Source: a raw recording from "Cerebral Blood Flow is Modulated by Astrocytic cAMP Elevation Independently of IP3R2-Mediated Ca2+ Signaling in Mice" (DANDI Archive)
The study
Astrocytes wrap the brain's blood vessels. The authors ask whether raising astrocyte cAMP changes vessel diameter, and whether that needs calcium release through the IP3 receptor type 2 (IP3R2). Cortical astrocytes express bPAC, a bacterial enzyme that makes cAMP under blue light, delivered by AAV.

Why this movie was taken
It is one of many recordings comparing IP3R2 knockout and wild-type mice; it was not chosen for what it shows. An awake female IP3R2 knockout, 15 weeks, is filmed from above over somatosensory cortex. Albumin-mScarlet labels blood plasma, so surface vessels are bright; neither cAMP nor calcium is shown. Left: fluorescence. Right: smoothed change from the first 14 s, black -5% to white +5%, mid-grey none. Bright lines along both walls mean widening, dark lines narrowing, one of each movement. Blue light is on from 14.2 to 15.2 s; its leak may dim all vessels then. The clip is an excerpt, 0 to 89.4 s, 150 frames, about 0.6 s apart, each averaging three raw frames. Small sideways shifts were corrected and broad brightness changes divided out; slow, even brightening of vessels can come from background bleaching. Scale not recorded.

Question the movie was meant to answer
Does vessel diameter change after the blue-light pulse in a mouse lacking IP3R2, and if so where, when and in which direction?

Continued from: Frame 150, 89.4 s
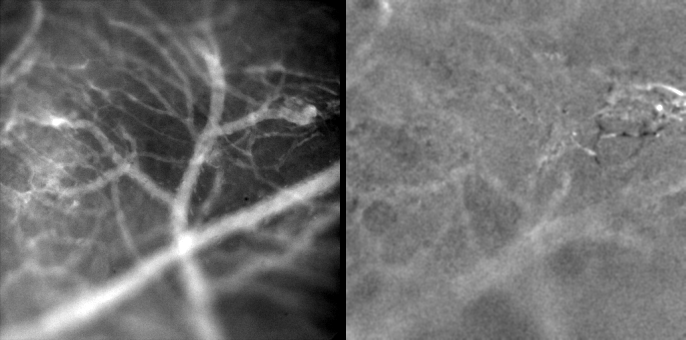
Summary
Surface vessels supply and drain this awake mouse's cortex. Mural cells set arteriolar tone, while thin-walled veins follow pressure and volume more passively. Astrocyte endfeet can influence that tone, and bPAC should raise astrocytic cAMP here without IP3R2. Plasma albumin reveals a wide trunk, probably a vein, and a branching stem, probably an artery.

Before the light, the trunk narrowed by about 3% at 4.8 s and widened by about 4% at 9.6 s. At 14.4 s all large vessels dimmed across their width, as light leak predicts, and largely recovered by 15.6 s. A widening of 2 to 3% at 16.2 to 16.8 s was gone by 17.4 s. The trunk then widened by about 3.5% at 24.0 and 37.8 s, 6% at 47.4 to 48.0 s and 9% at 65.4 s, each time for a few seconds with neighbouring vessels filling, and was about 2% narrow from 26.4 to 30.0 and 51.6 to 54.0 s. The stem gained about half a percent of signal by 25 to 30 s and kept it, apart from brief dips as the veins filled; its width stayed within about 1%. In the fine loop, plasma and red cells probably alternated throughout.

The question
The movie answers partly. Vessel diameter does change after the pulse: the probable vein narrows (28.2 s) and widens (47.4 to 48.0 and 64.8 to 65.4 s) along both walls. These changes go both ways, reverse within seconds and resemble smaller ones before the light (4.8 and 9.6 s), so I cannot attribute them to cAMP. The largest come 32 and 50 s after the light, whereas a bPAC-driven cAMP signal in cultured neurons halved in 10 s (PMC8522238). The swelling at 16.2 s could be a reaction to the flash: in another recording of this mouse a trunk swelled by about 12% at 15.6 s, and in one other knockout a vessel swelled by 8% at 16.8 s, both briefly. The probable artery shows no clear paired widening or narrowing; a change of 2% should have been measurable, a smaller one might not. The dimming at 14.4 s is not evidence of constriction. No lasting light-locked diameter change was established through 89.4 s, but one recording, without visible cAMP, cannot exclude a weak response or show what IP3R2 contributes.

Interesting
1. The probable veins fill together in brief surges (47.4 and 65.4 s), then neighbours drop below baseline. The brain shifts slightly with or about a second before the surges at 9.6, 24.0, 47.4 and 65.4 s, which supports venous pressure rising as the mouse moves or strains; the surge at 37.8 s came without a clear shift. I am fairly confident of the widening, less so of its cause, because locomotion in other work first lowers blood volume in large draining veins (PMC11931294). Recording locomotion, breathing and venous diameter together would test it.

2. The fine loop switches segment by segment between plasma-rich and dark, usually within a second or two but sometimes holding for many seconds (one arm dark from 13.8 to 25.8 s), while other fine vessels mostly do not. Low flow may let red cells pause and reroute in this patch; capillary red-cell flux is more uneven in upper cortical layers than at layer IV (PMC6636997). I am confident that the content changes, moderately so that red cells cause it. Fast two-photon line scans with labelled red cells would show flux and stalls.

3. The stem often brightens as the probable veins empty and loses its gain as they refill (37.8, 46.8 and 75.0 s). The same opposition was present before the light, so bPAC does not cause it. Arterial and venous volumes may trade off in the closed skull, but the pattern failed at 48.6 s, and focus shifts or the division of broad brightness could mimic it. My confidence is low. Volumetric imaging of both diameters, with flow direction to identify each vessel, would decide.

